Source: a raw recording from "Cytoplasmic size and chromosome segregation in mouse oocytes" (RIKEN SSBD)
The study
The authors make the cytoplasm of mouse oocytes smaller or larger, film controls alongside, and ask whether cytoplasmic volume matters for the acentrosomal spindle, the chromosomes and anaphase entry in meiosis I.

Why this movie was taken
It is one of several recordings filed under Figure 1C, and was not chosen for what it shows. Whether this oocyte is a control, halved or doubled was not recorded, nor was its stage at the first frame. Left: confocal fluorescence, maximum projection of 11 planes 4 µm apart, so depth is lost. Markers are not named in the archive: green (EGFP channel) is probably spindle microtubules and magenta (mCherry channel) probably chromosomes, both inferred. Right: transmitted light, middle plane only. 162 frames, about 5.17 min apart, 0 to 832 min from the start of the recording; field 53 µm, so parts of the cell may lie outside it. 32 frames are missing and black. Jumps of the whole field are probably re-centring by the microscope. Contrast is fixed per channel for this movie, so a weak channel can show mostly background; images are smoothed and bleaching is uncorrected.

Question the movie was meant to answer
How do the spindle and chromosomes behave over time in an oocyte of a given cytoplasmic size?

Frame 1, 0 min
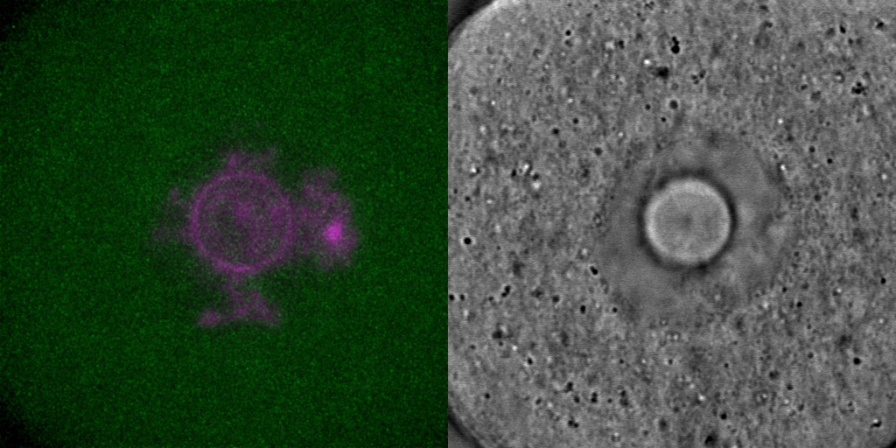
This is a fully grown mouse oocyte, still in prophase I with its nucleus, the germinal vesicle, intact. A smooth, organelle-poor nucleus about 20 µm across lies within granular cytoplasm and holds one dense nucleolus of about 10 µm. The probable chromosome marker rings that nucleolus, with strands and a bright clump, perhaps clustered pericentromeric heterochromatin, elsewhere in the nucleus. This resembles the "surrounded nucleolus" arrangement, which in other studies marks transcriptionally quiet oocytes competent to mature. The probable microtubule marker is diffuse, with no spindle or asters resolved, as expected before nuclear breakdown.

Normally, high cAMP keeps CDK1 inactive; once CDK1 activates, the envelope breaks down and the chromatin condenses into bivalents. Oocytes lack centrioles, so multiple microtubule-organizing centres and chromatin-driven nucleation build the spindle. Kinetochores then attach and bivalents align, until APC/C activity triggers anaphase and a small polar body is extruded.

The experiment asks whether cytoplasmic volume alters this sequence. More cytoplasm could supply more spindle material, yet dilute nuclear factors and the checkpoint signal from unattached kinetochores. The oocyte exceeds the field, but the short arcs of cortex in the corners fit a circle about 65-70 µm across. Halving or doubling a 70 µm oocyte would give about 56 or 88 µm, so this size suits unaltered volume best, though such short arcs cannot settle it.

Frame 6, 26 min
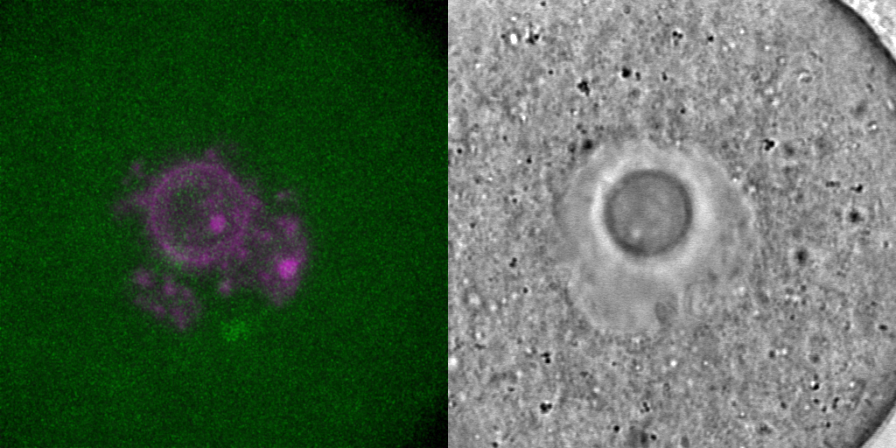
The oocyte is still in prophase with its nucleus intact, but microtubule organisation has begun beside the nucleus. The probable microtubule marker, nearly uniform at first, shows faint patches near the nuclear margin from about 5 min, and by 26 min one compact focus stands out there. This is probably a microtubule-organizing centre gaining nucleating activity. In other mouse oocytes PLK1 becomes active on such centres at meiotic resumption, before the envelope breaks down (PMC4319955), so the focus could be an early sign of resumption without being its final step. It lies close to a notch in the uneven nuclear border. In other mouse oocyte studies, dynein and microtubules deform the envelope at such sites, so pulling is plausible here, though force is not visible.

The chromatin ring around the nucleolus persists. It looks grainier and the strands elsewhere more clumped, but the chromosome signal has hardly brightened or compacted, so condensation is not established. The nucleolus remains whole and cytoplasmic granules are still excluded from the nucleus, so breakdown has not happened. The nucleolus's reversal from light to dark probably reflects focus, not nucleolar change. No spindle has formed.

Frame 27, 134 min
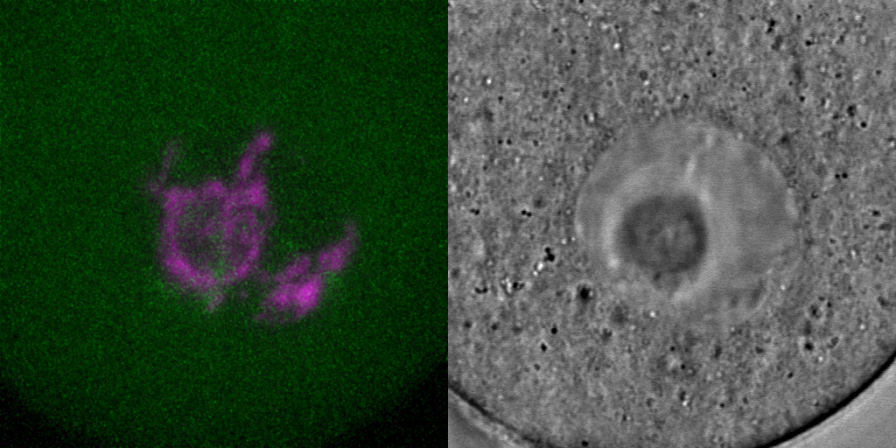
The oocyte held in prophase for most of this interval, then moved abruptly into chromosome condensation between 114 and 134 min. Until then the nucleolus stayed sharply round, with a small vacuole-like inclusion, and the microtubule focus persisted beside the nucleus without building a spindle, while the nuclear outline became rounder.

By 134 min the chromatin around the nucleolus has gathered into thick, bright cords. One extends into the nucleoplasm and is also visible in transmitted light, while the separate clump has become elongated rods. The nucleolus has lost its crisp edge and looks smaller and uneven, suggesting disassembly, though focus may contribute. Rising CDK1 activity probably drives both changes, through condensin loading and shutdown of nucleolar organisation.

The nucleus also left the cell centre as condensation began: its chromatin lay about 31 µm from the nearest cortex at 114-119 min and about 25 µm by 134 min. What moves it is not reported; cytoplasmic actin or microtubules are candidates.

The nuclear border is fainter in places, but granules remain excluded, so breakdown is probably close or just starting. Faint microtubule signal now lies near and over the nucleolar chromatin; the projection cannot show whether microtubules have entered the nucleus.

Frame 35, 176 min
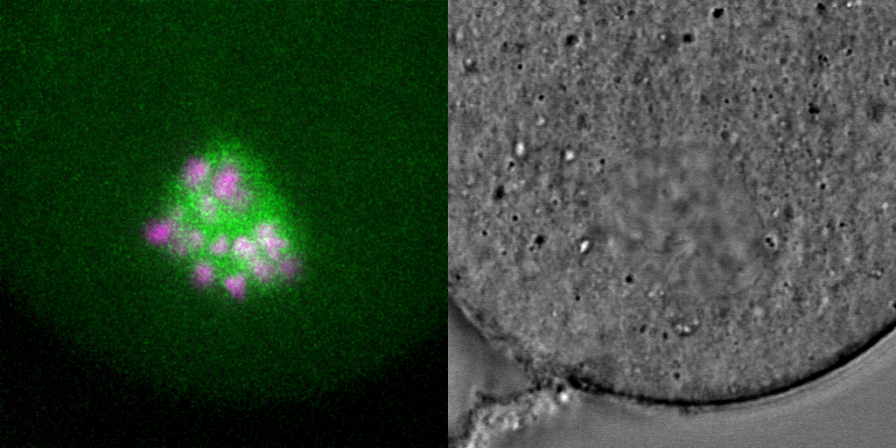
The oocyte has undergone nuclear breakdown and is now in early prometaphase, building a microtubule mass among its chromosomes. Between 134 and 140 min the smooth nuclear outline vanished and the nucleolus was reduced to a faint dark remnant, so breakdown took place within about one frame interval.

The chromatin first drew together, from about 24 µm across to 16 µm by 150 min, as the perinucleolar ring collapsed. It then resolved into separate compact bodies, probably condensed bivalents; overlap prevents counting the expected 20.

The probable microtubule marker was only patchy at the chromatin edge at 140 min, lay between chromosomes by 150 min, and strengthened steadily from 160 min. Chromatin-generated Ran-GTP and the microtubule-organizing centres now able to mix with the chromosomes probably drive this assembly. Many chromosomes now lie toward the margin of the mass, perhaps pushed outward by growing microtubules. The mass is wedge-shaped, without two clear poles or a metaphase plate, and in transmitted light it occupies a fibrous, granule-poor zone.

The chromosome set is also moving toward the cortex before any bipolar spindle exists: the distance from its centre to the nearest cortex fell from about 24 µm at 140-150 min to about 20 µm by 171-176 min, while the visible arcs still fit a cell about 70 µm across. Other mouse oocytes usually migrate later, 4-7 h after breakdown (PMC6168559), so this early shift may be nuclear off-centring continuing rather than classical spindle migration.

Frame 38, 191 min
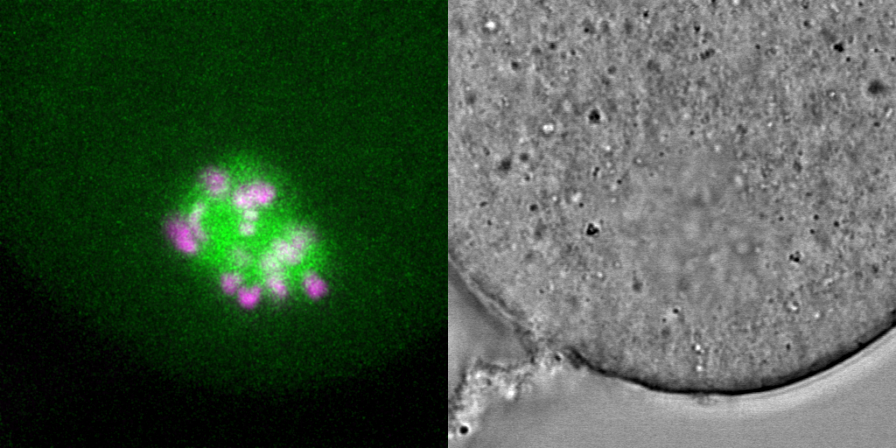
The oocyte is consolidating its microtubules into a denser core while its chromosomes redistribute toward the outside, an early prometaphase rearrangement. At 176 and 181 min several small chromosome bodies still lay scattered through the middle of the mass. By 191 min a strong, nearly chromosome-free patch of the probable microtubule marker occupies much of that middle, and most bodies sit in clumps around it, so the outward pushing suggested earlier gains support. The few bodies still overlying the core may lie on its upper or lower surface, since the projection loses depth.

In other mouse oocytes, chromosomes similarly move to the surface of a microtubule ball, forming a "prometaphase belt" before stable biorientation. Microtubule growth and chromosome-arm kinesins such as Kid probably contribute here. The arrangement is still irregular, with no clear poles or plate. The chromosome set spans about the same distance as before, roughly 18 µm, so this is rearrangement rather than spindle elongation.

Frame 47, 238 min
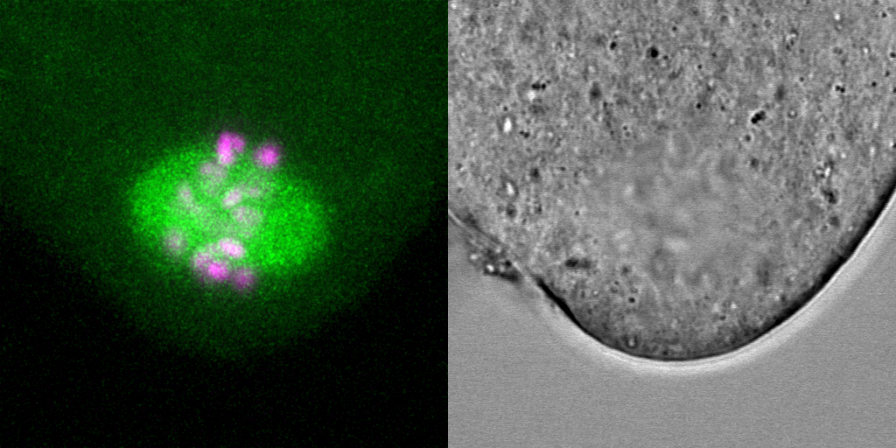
The oocyte has turned its microtubule mass into a bipolar spindle, and its chromosomes are beginning to congress. By 207 min the probable microtubule marker had elongated from roughly 21 to 24 µm, and by 217 min, at about 25 µm, two chromosome-poor ends flanked a broad chromosome zone. Antiparallel sliding by kinesin-5 and sorting of microtubule-organizing centres toward the poles probably drive this, as in other mouse oocytes. By 238 min the spindle is broader and blunter, by about 1.5 µm, but only about 1 µm shorter, which could be real rounding or slight tilt.

The chromosomes gathered along the spindle axis, with the central 90% of their signal narrowing from about 13 µm at 217 min to 9 µm at 238 min, while several bodies stayed at or beyond the lateral margins. This supports the prometaphase-belt interpretation. Kinetochore attachment and arm forces probably guide congression, but the band remains uneven, so this is not yet a metaphase plate.

The spindle now lies about 16 µm from the nearest cortex, and the cortex over it has become more strongly curved. The cause is unclear; without chromosome separation this is not polar-body extrusion.

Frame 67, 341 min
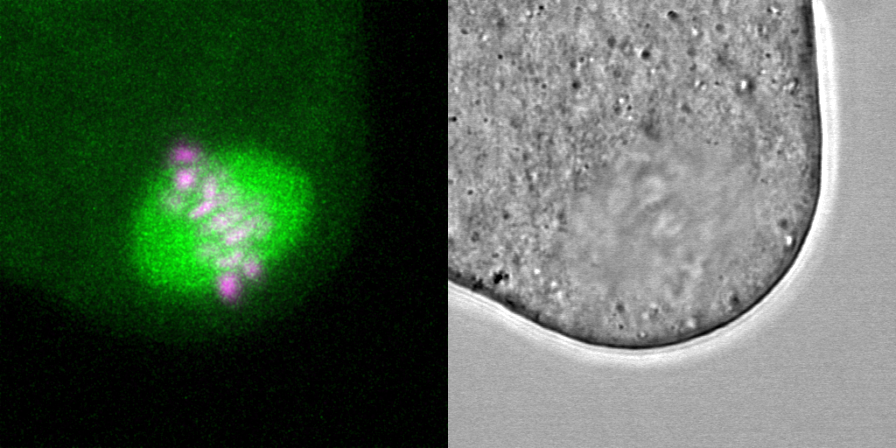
The oocyte is aligning its chromosomes across an established bipolar spindle and is now in late prometaphase, approaching metaphase I. The band did not tighten smoothly: the central 90% of the chromosome signal spanned about 9 µm along the spindle axis at 238 min and 8 µm by 253 min, opened at times to about 10 µm between 269 and 321 min, and narrowed to about 7 µm by 331-341 min. The spindle itself stays barrel-shaped with broad ends, about 22-24 µm long, so the chromosomes moved without clear spindle elongation.

Several bodies in the band now look elongated along the spindle axis, as expected if biorientation is stretching bivalents, though kinetochores are not marked. Attachment correction by Aurora kinases and plus-end motor forces probably continue, since a few bodies remain at the lateral margins and the plate is not tight.

The spindle has turned within the curved cortex, and the nearest cortex is now about 14 µm from the chromosomes rather than 16 µm, a slow continuation of the earlier approach. Actin-driven migration could explain it; reshaping of the cortex or cell rotation could also contribute. About 200 min after nuclear breakdown, no anaphase is visible.

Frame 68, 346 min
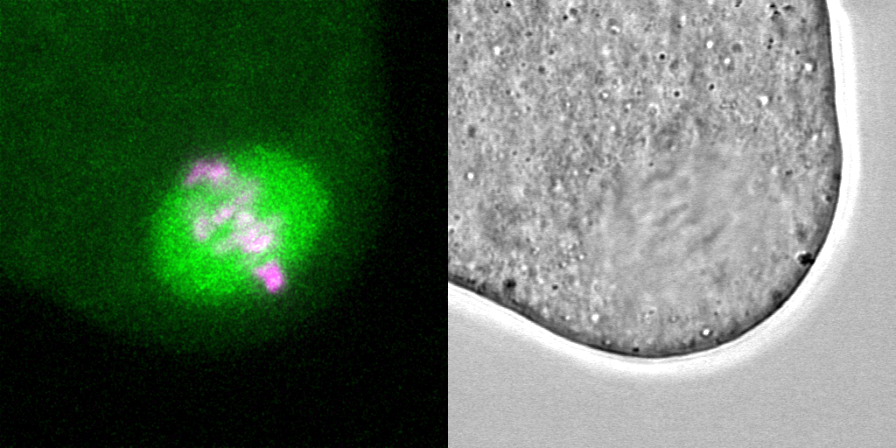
The oocyte remains in late prometaphase and is still adjusting chromosome positions within a stable spindle. The spindle kept its barrel shape, its length and its distance from the curved cortex, so the whole-field shift of about 2 µm is not spindle migration.

The chromosome band kept its width, about 7 µm along the spindle axis, and its ends stayed roughly 16 µm apart. The main change is local: bodies at one lateral margin have drawn together. They may be moving in from the spindle's edge, but slight tilt or rotation, with depth lost in the projection, could also explain this. The middle of the band is irregular and no tighter than before, so alignment is incomplete.

In transmitted light, several dark streaks over the chromosome zone now run along the spindle axis. They may be stretched bivalents, which would support biorientation, or microtubule bundles newly in focus. Homologues have not separated into two sets, so anaphase has not begun.

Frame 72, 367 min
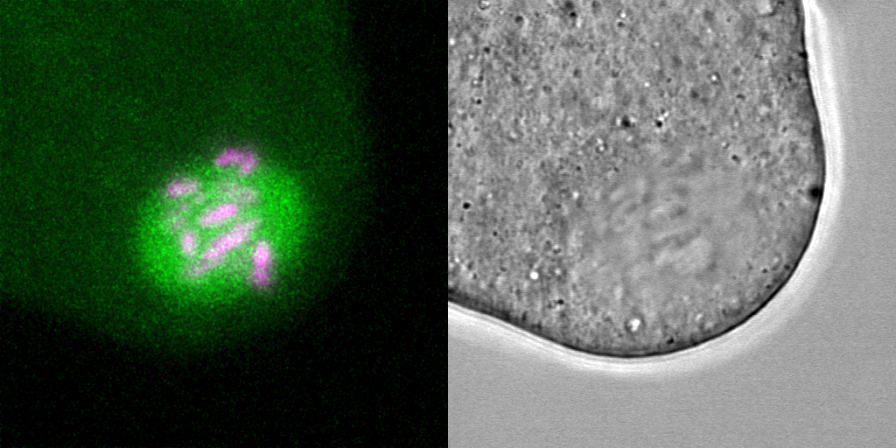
The oocyte is still in late prometaphase, and its chromosome band has loosened rather than tightened. The bodies that looked gathered at one lateral margin at 346 min spread apart again by 351-357 min, so their convergence was transient, not lasting congression. By 367 min the chromosome zone is roughly 10 µm wide along the spindle axis, up from about 7 µm, and a few bodies remain at or just outside the spindle's margins.

In the central zone, several bodies are now clearly drawn out along the spindle axis, and transmitted-light streaks run the same way. This strengthens the case for stretched bivalents, whose cohesion and chiasmata resist opposing kinetochore pull. The longest streak, near 10 µm, is probably overlapping bivalents. Marginal bodies may still be correcting attachments, though no kinetochores are marked.

The spindle looks only about 1 µm shorter than at 346 min. A tilted plate projects as a wider band, and a tilt of ten degrees or so could add about 2 µm while shortening the spindle this little, so tilt may explain much of the broadening. Its distance from the cortex is nearly unchanged, and homologues have not parted into two sets, so neither migration nor anaphase is evident.

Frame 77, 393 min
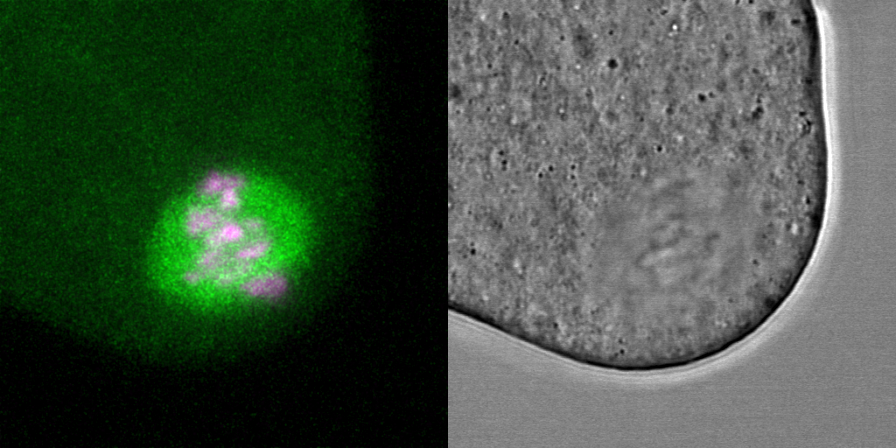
The oocyte remains in late prometaphase, with some chromosomes still leaving and rejoining the equatorial band. At 372 and 377 min several bodies lay well off the equator, toward the pole facing the cell interior, widening the chromosome zone to about 13-14 µm along the spindle axis. By 393 min no body is resolved there and the zone is roughly 9-10 µm wide. These bodies probably congressed during the unrecorded minutes, though spindle tilt could mimic this.

At the lateral margin nearer the cortex, chromosomes at first lay across the spindle axis, looked two-lobed at 377 min and now lie roughly along it. This could be a bivalent reorienting as kinetochore attachments are corrected, but overlap and the gap prevent following one chromosome. Stretched bodies persist in the centre.

The spindle and cortex shifted together, so the spindle has not migrated. About 255 min after nuclear breakdown, homologues have not separated. Incomplete alignment may be sustaining checkpoint inhibition of APC/C, but neither is reported here.

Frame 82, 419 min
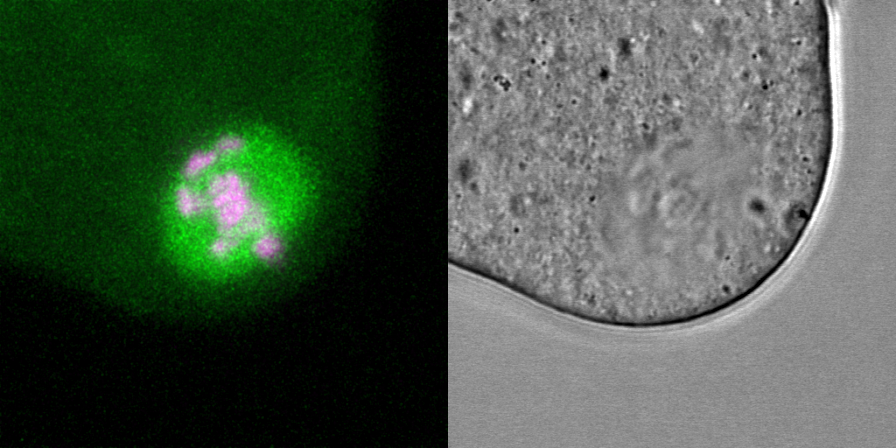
The oocyte remains in late prometaphase, and its chromosomes are still not held in a stable plate. At 403 min most bodies formed a slanted, nearly continuous band across the spindle, about 6 µm wide. By 413 min one body stood clearly apart toward the interior-facing pole and the band had widened to about 8 µm; at 419 min several bodies form an arc along that side, about 5 µm from a bright central clump. The congression I inferred at 393 min was therefore either short-lived or partly a projection effect.

Slight spindle tilt could explain much of this: a partly hollow chromosome belt seen more obliquely would project as an arc and a clump. The axial streaks in transmitted light have given way to ring-like profiles, which fits. The microtubule mass, however, is still oval, about 19 by 15 µm, and almost unchanged since 393 min, so any extra tilt is modest. Alternatively, bivalents with uncorrected attachments are leaving the equator.

The arc and clump are unequal, and other bodies remain at the margins, so this is not homologue separation. About 280 min after nuclear breakdown there is still no anaphase; the spindle lies about 13 µm from the nearest cortex, perhaps 1 µm closer than before.

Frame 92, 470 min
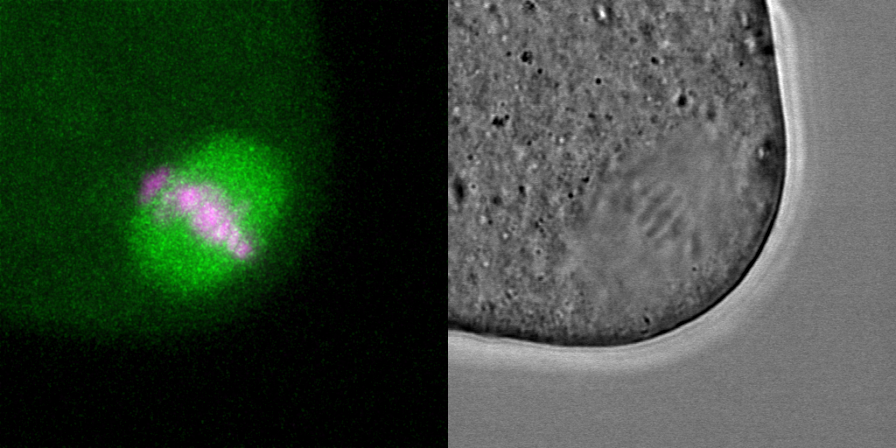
The oocyte has brought most chromosomes into its tightest equatorial band so far and now looks close to metaphase I. Bodies were still scattered widely across the microtubule mass at 429 and 434 min, but by 444 min most lay in one slanted band. One body stood off briefly at 460-465 min, and at 470 min the band is about 5 µm wide, narrower than the 7 µm seen at 341 min.

Regular parallel streaks reappeared along the spindle axis in transmitted light as the band formed, and fit stretched, bioriented bivalents lying side by side. The microtubule mass kept its oval outline, about 19-20 by 14 µm, while the band closed. Either a small change of tilt brought the belt edge-on, which would barely alter spindle length, or the chromosomes really congressed; probably both contribute.

At least one body remains at the interior-facing lateral margin, mostly outside the microtubule mass, so alignment looks incomplete. About 330 min after nuclear breakdown, homologues have not separated. The spindle lies about 12.5 µm from the cortex, still edging closer.

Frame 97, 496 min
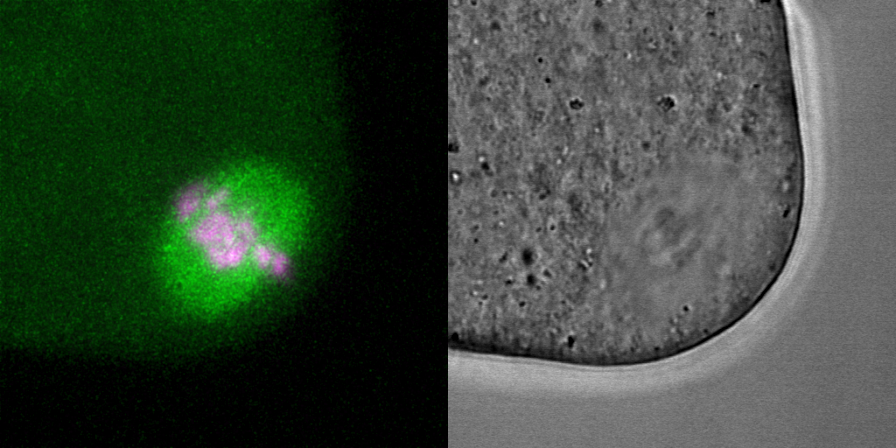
The oocyte still holds most chromosomes in a metaphase-like band, while one body at its edge leaves the equator and probably returns. The band, about 5 µm wide at 470-481 min, is only slightly broader at 496 min, near 6 µm, and the spindle keeps its length of about 19-20 µm. Transmitted-light streaks have partly given way to a ring-like profile, so a small tilt may explain this broadening.

Chromosomes at the cortex-facing lateral margin moved most. They splayed apart at 475 min, and by 486-491 min one body stood 4-5 µm clear of its nearest neighbour, displaced toward one pole at the spindle's edge. At 496 min two bodies at that margin are back in line with the equator; one is probably the same chromosome, though the 5 min sampling cannot prove it. Opposite, a body has stayed mostly outside the microtubule mass throughout. Such peripheral bivalents may lack stable biorientation and could contribute checkpoint signalling, which is not reported here; in other mouse oocytes, though, rare misaligned bivalents do not block division (PMC3898714).

About 360 min after nuclear breakdown, anaphase has not begun.

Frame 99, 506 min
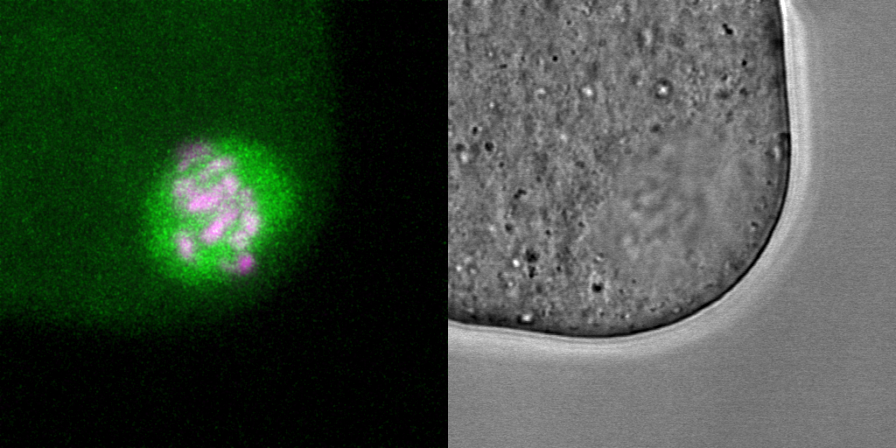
The oocyte's chromosome band has opened into separate bodies without starting anaphase, so it remains in late prometaphase or metaphase I. The compact central cluster loosened by 501 min, and by 506 min it resolves into several rods, the clearest about 5-6 µm long, lying along the spindle axis. Their shape fits bivalents stretched by opposing kinetochore pull and still held by chiasmata, and the short streaks back in transmitted light agree.

One body now stands apart toward one pole and lies partly across the axis, and the chromosome zone is about 9-10 µm wide. That body may have lost stable biorientation. However, the microtubule mass is also slightly rounder and shorter, about 18 µm, so tilt of the chromosome belt could explain both the spread and this body's apparent displacement. The bodies at the two lateral margins persist.

About 370 min after nuclear breakdown, homologues have not formed two sets, and the spindle's distance from the cortex, about 12 µm, has not changed in these 10 min.

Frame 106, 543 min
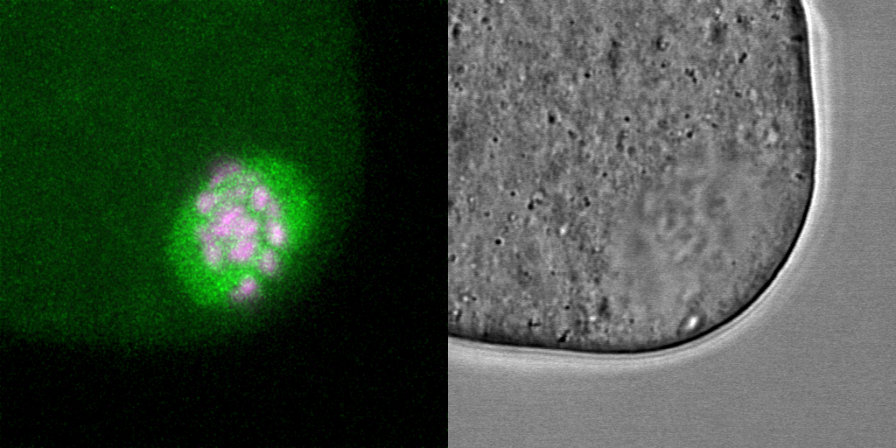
The oocyte remains in late prometaphase or metaphase I, with at least one chromosome still poorly held at the equator. The body at the cortex-facing lateral margin moved away from its neighbours after 506 min. By 517 min it lay almost wholly outside the microtubule mass, about 6 µm from the nearest other chromosome and displaced toward one pole. At 522 min it appeared drawn out into a curved bar along the spindle's edge, and by 527 min it was no longer isolated and a clump sat at that margin, so it probably rejoined the belt. It stayed beside the belt at 533-538 min, and at 543 min a body again stands off there, perhaps the same bivalent. Such repeated excursions suggest unstable biorientation better than tilt alone does.

The rest of the set changed as tilt would predict. A compact slanted band with axial streaks at 527 min opened by 533 min, and by 543 min it was a ring of bodies around a central clump, with ring-like transmitted-light profiles. This supports a belt seen obliquely over true dispersal.

About 405 min after nuclear breakdown, homologues have not separated; in other mouse oocytes anaphase I usually comes at 7-9 h (PMC6168559). The spindle now lies about 11.5 µm from the cortex, against 14 µm at 341 min, so it is still slowly approaching.

